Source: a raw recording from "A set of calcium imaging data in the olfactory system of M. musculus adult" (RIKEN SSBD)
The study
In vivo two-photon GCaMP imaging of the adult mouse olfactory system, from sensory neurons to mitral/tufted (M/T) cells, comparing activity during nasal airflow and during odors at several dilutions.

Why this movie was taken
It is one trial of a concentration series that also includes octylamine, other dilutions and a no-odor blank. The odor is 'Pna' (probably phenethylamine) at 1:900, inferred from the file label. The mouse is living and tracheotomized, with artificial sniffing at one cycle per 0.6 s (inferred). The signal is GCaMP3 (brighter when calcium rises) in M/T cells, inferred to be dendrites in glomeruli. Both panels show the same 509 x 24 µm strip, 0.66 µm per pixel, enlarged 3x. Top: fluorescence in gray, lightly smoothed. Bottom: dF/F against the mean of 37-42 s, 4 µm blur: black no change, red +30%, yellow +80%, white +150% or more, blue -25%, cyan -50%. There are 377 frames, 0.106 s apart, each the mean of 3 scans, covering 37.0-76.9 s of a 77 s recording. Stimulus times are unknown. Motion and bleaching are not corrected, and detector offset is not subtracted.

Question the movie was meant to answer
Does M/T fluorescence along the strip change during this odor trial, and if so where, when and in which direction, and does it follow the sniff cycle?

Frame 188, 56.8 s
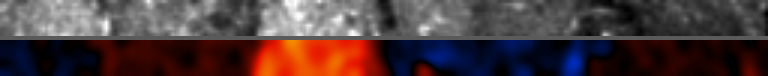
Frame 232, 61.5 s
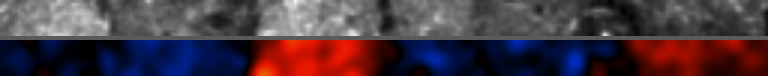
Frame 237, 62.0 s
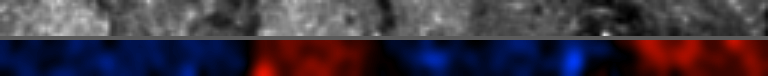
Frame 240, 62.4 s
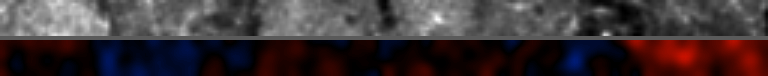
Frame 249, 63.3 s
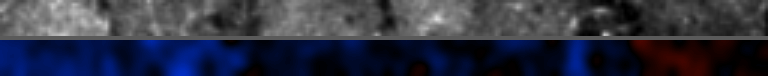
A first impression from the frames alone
Far-end tufts gain calcium a second time as the third glomerulus loses it. Seen: the far end is weaker at 60.9 s and stronger at 61.5–62.4 s, while the third glomerulus collapses. Notes put the far end at about +18% at 59.4 s, +7% at 60.9 s and +20% at 61.8 s. A merely slower, longer response would not predict a sag followed by a new peak. Inference: release from lateral inhibition, an off-type response, or a summed late volley. The region is dim and noisy, and the blank also has a brief small rise there.

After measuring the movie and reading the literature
Weak smell unit brightens again near odor end
In both of the two trials with this odor, a weakly responding patch of the mouse's smell-processing region brightened a second time as the strongest patch went quiet, but with one trial per dose this could still be chance, and its cause is untested.

The decisive tests, repeats with varied odor duration and a block of inhibition, cannot be run on these files. What follows is what one trial per dose allows.

In this trial the third glomerulus responds strongly to phenethylamine (1:900), pulsing with each artificial sniff. The far end of the strip, roughly 250 um away, responds weakly. The first reader saw it sag and peak again as the third glomerulus collapsed.

The sag and second peak are in the pixels: 47% at 59.4 s, 31% at 60.8 s, 55% at 61.7 s in linearized gray, or about +15, +9.5 and +17% in the colored panel. All parts of the region share it, and frame duplication, saturation and measurable shift do not explain it. Averaging three scans per frame cannot make a sniff-long bump.

Whether it exceeds spontaneous activity is unresolved. It beats every null window as a simple step (20.9 against 16.6) and against a flat sniff fit. It does not when the fit may slope (p = 0.19), and the blank contains an equally large step at 57.5 s.

Coincidence gives the better argument. A far-end peak accompanies the fall of the third glomerulus in 2 of 2 phenethylamine trials, within about 0.1 s of half-fall, though only 1 of 2 is above null in size. The leftmost glomerulus, on the other side of the active one, brightens on the same sniff in 2 of 2 with a flat fit, but 1 of 2 with a sloping fit. In 1 of 1 blank, both regions dip then. 

Two cautions came from rechecking. The 1:300 events are about 0.2 s earlier, but so is its sniffing, by about 0.28 s; the bumps may follow the sniff rather than the third glomerulus. And the two regions already fluctuate together before odor in these two trials, r about 0.46, so they are not independent witnesses.

I put offset-linked activity at about 60%, with release from inhibition at about 30%, odor washout acting on sensory neurons about 20% and airflow about 10%. Chance is about 33%. Suppression during odor was not seen, and no result here shows cause.

Such events are already known. The nearest paper opened, PMC13066794, images M/T dendrites in mouse glomeruli, finds anticorrelated OFF responses and rebound, and proposes release from inhibition. M/T cells signaling concentration decrements sniff by sniff are also known (PMC6397952). What could be new is only the one-sniff form under artificial sniffing. The probable source paper could not be opened, so whether it plots this trial is unknown.

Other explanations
Spontaneous slow bump that happens to fall at offset, about 33%: for, the blank's equal step at 57.5 s, sloping-fit p = 0.19 and baseline co-fluctuation of the two regions; against, coincidence with offset in 2 of 2 trials. 
Changing odor concentration acting on sensory neurons (antagonism, inhibition or a non-monotonic dose response during washout), about 20%: fits the timing equally well; not testable, because no sensory terminals were imaged in this strip. 
Airflow or valve transient, about 10%: for, the blank also changes near 55 and 61.6-62.2 s in the fourth and fifth glomeruli; against, leftmost and far regions dip in 1 of 1 blank. 
Ordinary sniff modulation or a summed late volley, about 5%: explains the first upstroke, less well the missing trough at 61.5 s. 
Motion, focus, averaging or display artefact, about 2%. Each frame is the mean of 3 scans within 0.106 s, which cannot make a bump lasting about 0.6 s. Gray black-level removal inflates percentages about 3x but not timing, and the colored panel shows the same sag and peak. The narrow strip could hide focus change.

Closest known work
Nearest: PMC13066794 (opened in passages): two-photon imaging of M/T dendrites in glomeruli of awake mice, 5 s odors, ten trials per block; anticorrelated ON and OFF glomerular responses, rebound excitation after suppression, release from inhibition proposed. Same: imaging site, excitation after offset, proposed mechanism. Left as new: only the possible one-sniff form, on top of an ON response, with artificial sniffing. 
PMC6397952 (opened in passages): some M/T cells signal concentration decrements from sniff to sniff. Same: single-sniff scale. Differs: spikes and concentration steps. 
PMC3578271 (opened in passages): juxtaglomerular OFF cells follow offset when odor duration varies. Differs: cell type. 
PMC3610170 (opened in passages): odor offset can seem to evoke M/T responses through sniff bursts in awake mice; here the sniff rhythm was steady. 
PMC8059884 (opened in passages): diverse, sometimes biphasic glutamate drive to M/T dendrites, which supports the peripheral rival. 
PMC11908152 (opened): no match for the offset or rebound terms searched. 
PMC6367436 (abstract only): sparse lateral inhibition from few glomeruli.

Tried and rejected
Timing lead of 1:300 as proof of locking to the third glomerulus: withdrawn, confounded by sniff phase (the printed phase sign is inverted, the raw peaks in a check confirm that 1:300 is earlier). In-sample residual SDs as significance: withdrawn after the extrapolation null. Curvature metric and pooled p < 0.0001: discounted, since a plateau followed by a fall scores high. Second glomerulus: bump at 1:300 only, within noise. Fourth and fifth glomeruli: no bump; recovery from a dip also seen in the blank. Dark gap: no significant second peak in phenethylamine. Octylamine 1:300 leftmost: no rise above null. Octylamine 1:2700 leftmost: about -20.5 during odor, -14.7 after, so partly a lasting recovery. First motion attempt in a check gave no output, replaced by a check.

